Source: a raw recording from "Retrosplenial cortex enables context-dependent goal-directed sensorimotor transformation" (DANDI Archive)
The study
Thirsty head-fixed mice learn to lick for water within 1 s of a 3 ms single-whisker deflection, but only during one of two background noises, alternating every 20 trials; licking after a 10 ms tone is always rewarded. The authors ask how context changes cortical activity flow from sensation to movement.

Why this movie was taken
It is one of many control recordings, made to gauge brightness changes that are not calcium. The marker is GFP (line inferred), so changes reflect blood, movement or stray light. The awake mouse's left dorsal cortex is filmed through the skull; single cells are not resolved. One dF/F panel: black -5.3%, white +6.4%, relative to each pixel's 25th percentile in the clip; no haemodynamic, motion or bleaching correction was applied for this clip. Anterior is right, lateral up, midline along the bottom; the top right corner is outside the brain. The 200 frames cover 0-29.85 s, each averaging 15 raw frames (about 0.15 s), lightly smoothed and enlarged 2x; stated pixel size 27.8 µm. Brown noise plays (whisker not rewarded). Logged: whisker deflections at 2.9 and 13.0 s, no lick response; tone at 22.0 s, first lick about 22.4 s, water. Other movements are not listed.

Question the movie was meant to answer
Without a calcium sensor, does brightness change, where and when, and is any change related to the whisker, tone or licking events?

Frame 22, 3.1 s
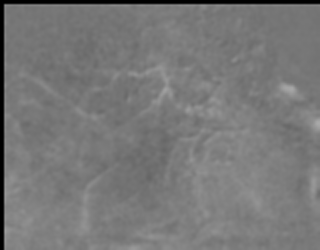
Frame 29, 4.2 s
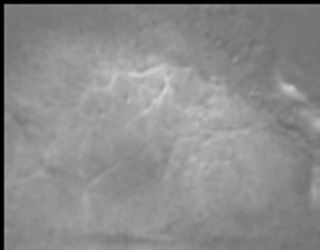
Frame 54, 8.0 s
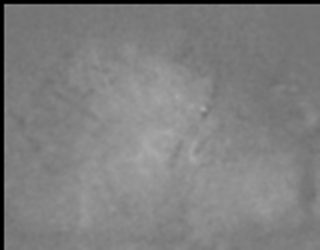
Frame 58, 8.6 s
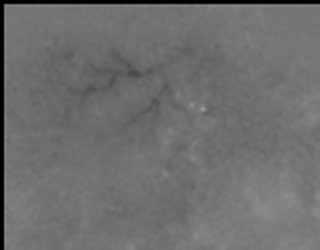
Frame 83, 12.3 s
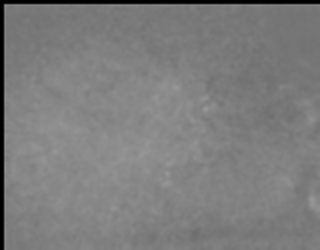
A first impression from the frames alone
The same medial patch darkens after each of the clearest movement episodes. Frames: signs of movement (vessel relief, brightening of the midline-draining vessel or midline) start near 2.2, 13.1 and 21.1-22.1 s. A dark patch medial to the tree follows at about 3.1-3.5 s, 14.4 s and 22.8 s onward. The darkenings without clear relief beforehand lie elsewhere: the lateral tree at 8.4-9.3 s, between its anterior branches at 10.5-10.9 s, and anteriorly at 18.6-20.4 s. Inference: the medial patch may be a stereotyped movement-linked hyperaemia, perhaps over limb or trunk somatosensory cortex, with lags of roughly 1 s. This would separate movement-linked filling from other spontaneous filling by place. Three episodes in one clip are few, and the patch could be partly optical.

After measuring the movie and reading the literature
A cortical patch usually darkens after mouse movement
After 11 of 15 detected movements in three mice, one patch of cortex near the approximate limb-touch area darkened relative to the rest for one to two seconds, most likely because extra blood flowed in, as is already known for locomotion.

Some tests this claim needs could not be run: there was no haemoglobin channel, no limb video, and no recording of neural and blood signals in the same animal. One test went against it: the patch is not strictly tied to movement.

When a mouse moves, the cortex that feels the limbs becomes active and draws in blood. With only GFP in the cortex, that blood should show as a dark patch, because haemoglobin absorbs light. The first reader saw such a patch after three movement episodes. All 3 of 3 hold up: the deepest darkening falls at nearly the same place, about 45% across and 60% down the frame, with relative falls of about 1.2, 1.35 and at least 3.5 percentage points.

Across four GFP movies from three mice, 11 of 15 motion onsets are followed by a relative fall below -0.4%; without the movie that suggested the patch, 8 of 12. Shifted times average zero, and the result survives four detection thresholds. The darkest point lies within 1 mm of the patch in 9 of 15, against 9% expected by area. It remains after removing local sensitivity to global brightness, though less cleanly in two movies.

Several measurements limit the reading. Four movements gave no such fall, one of them a rise. Absolute darkening occurs in only 8 of 15; in the rest of the relative cases, brightening elsewhere contributes. Motion-free windows also show the fall in 14-34% of cases, and a resting darkening in the main movie has a similar change map. Two of four movies are not significant alone. In 8 of 15 the fall is under way within 0.3 s, earlier than arterioles are reported to dilate; late motion detection or an optical component could be responsible. Only the trough, near 1.5 s, has the expected lag.

Blood is inferred, but vessels branching through the patch darken in the strongest episodes. In two calcium-sensor mice the same place brightens with movement at zero lag, clearly in one and weakly in the other. This fits neural activity first and blood later, but across different animals. Limb identity rests on approximate coordinates: the patch lies slightly behind the authors' forepaw site. Licking or arousal may contribute.

The source passages read do not describe the patch. Published work already reports raised blood volume in forelimb/hindlimb cortex during locomotion, with frontal cortex unchanged or opposite (PMC6893036), says brief twitches suffice (PMC8802326), and shows that GFP reports such changes (PMC12119086). The observation is real, its cause probable but untested, and the phenomenon already known.

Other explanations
1. Optical or motion artefact (tilt, focus, displacement) as the main cause: about 8%. For: relief and bone-edge flashes accompany episodes; the fall often starts at once. Against: the patch is diffuse, outlasts the relief (14.0-14.8 s, motion over by 13.5 s), troughs late, and keeps its place in three mice. It may still contribute to the first 0.3 s.
2. Global vascular fluctuation amplified by local sensitivity: about 12% as the whole cause. For: the patch lies in the 70th-99th percentile of quiet gain; motion-free windows darken it too. Against: after removing that gain the patch pixel is still in the lowest 0.06% (main), 0.9% (PB201 second session; minimum at 50,56%, only 34 quiet frames), 3.9% (PB194; minimum 52,66%) and 1.6% (PB193).
3. Whisker response: below 3%. Whisker S1 relative change in main is -0.13, +0.02, -0.02; episodes 1 and 3 begin before the stimulus. Episode 2 begins just after the 13.0 s deflection, so its movement may be stimulus-triggered.
4. Licking, jaw or arousal drive rather than limbs: cannot be excluded as a contributor. Strong episodes often include licking; tongue/jaw S1 also darkens in PB201's second session (-1.59, -1.25). Against as sole cause: patch falls with no logged lick response in main episodes 1 and 2 and in PB193's three.

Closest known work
Nearest: PMC6893036 (opened in passages; Nat Commun 2019). In awake head-fixed mice locomotion lowers 530 nm reflectance (more blood volume) in forelimb/hindlimb S1, with no change or a slight opposite change in frontal cortex. Same: approximate place and sign. Differs: reflectance, running bouts of 5 s or more, measured locomotion, thinned skull. Left as new: only that a similar pattern appears in GFP controls of this licking task.
PMC8802326 (opened in passages): brief twitches and postural adjustments drive robust blood-volume signals in somatosensory cortex; covers brief movements.
PMC7556878 (opened in passages): arterioles in forelimb/hindlimb S1 dilate with locomotion, onset 0.59 +/- 0.31 s, blocked by local muscimol.
PMC10592480 (opened in passages): paw regions show neuronal increases with haemoglobin rises during locomotion.
PMC12119086 (opened in passages): GFP changes at locomotion onset over dorsal cortex, attributed to haemodynamic occlusion, heterogeneous by area. Same contrast; limb cortex not singled out in the passages read.

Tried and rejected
Processing checks: 15-frame averaging blurs timing by about 0.15 s but cannot create a fixed patch. The per-pixel 25th-percentile baseline is a constant offset and cancels in the pre/post differences. Mean subtraction can make a patch look darker when the rest brightens: that applies where relative and absolute disagree (8 of 15 absolute against 11 of 15 relative). Black clipping understates the strongest events (patch clipped in 42% and 15% of samples in two PB201 onsets). Excerpting: one 30 s clip per session, selection unknown, so rates need not represent whole sessions.
Tests: threshold sweep, circular shifts, held-out movies; per-movie random-time p values were 0.019, 0.071, 0.067 and 0.002, so two of four movies are not individually significant. Events are few and autocorrelated; p values are approximate, with only three mice. Larger motion giving a deeper patch: not shown (Spearman -0.41, p = 0.13, n = 15). Strict exclusivity and clean spatial separation from spontaneous filling: rejected. The motion index misses limb movements that do not shift the image.

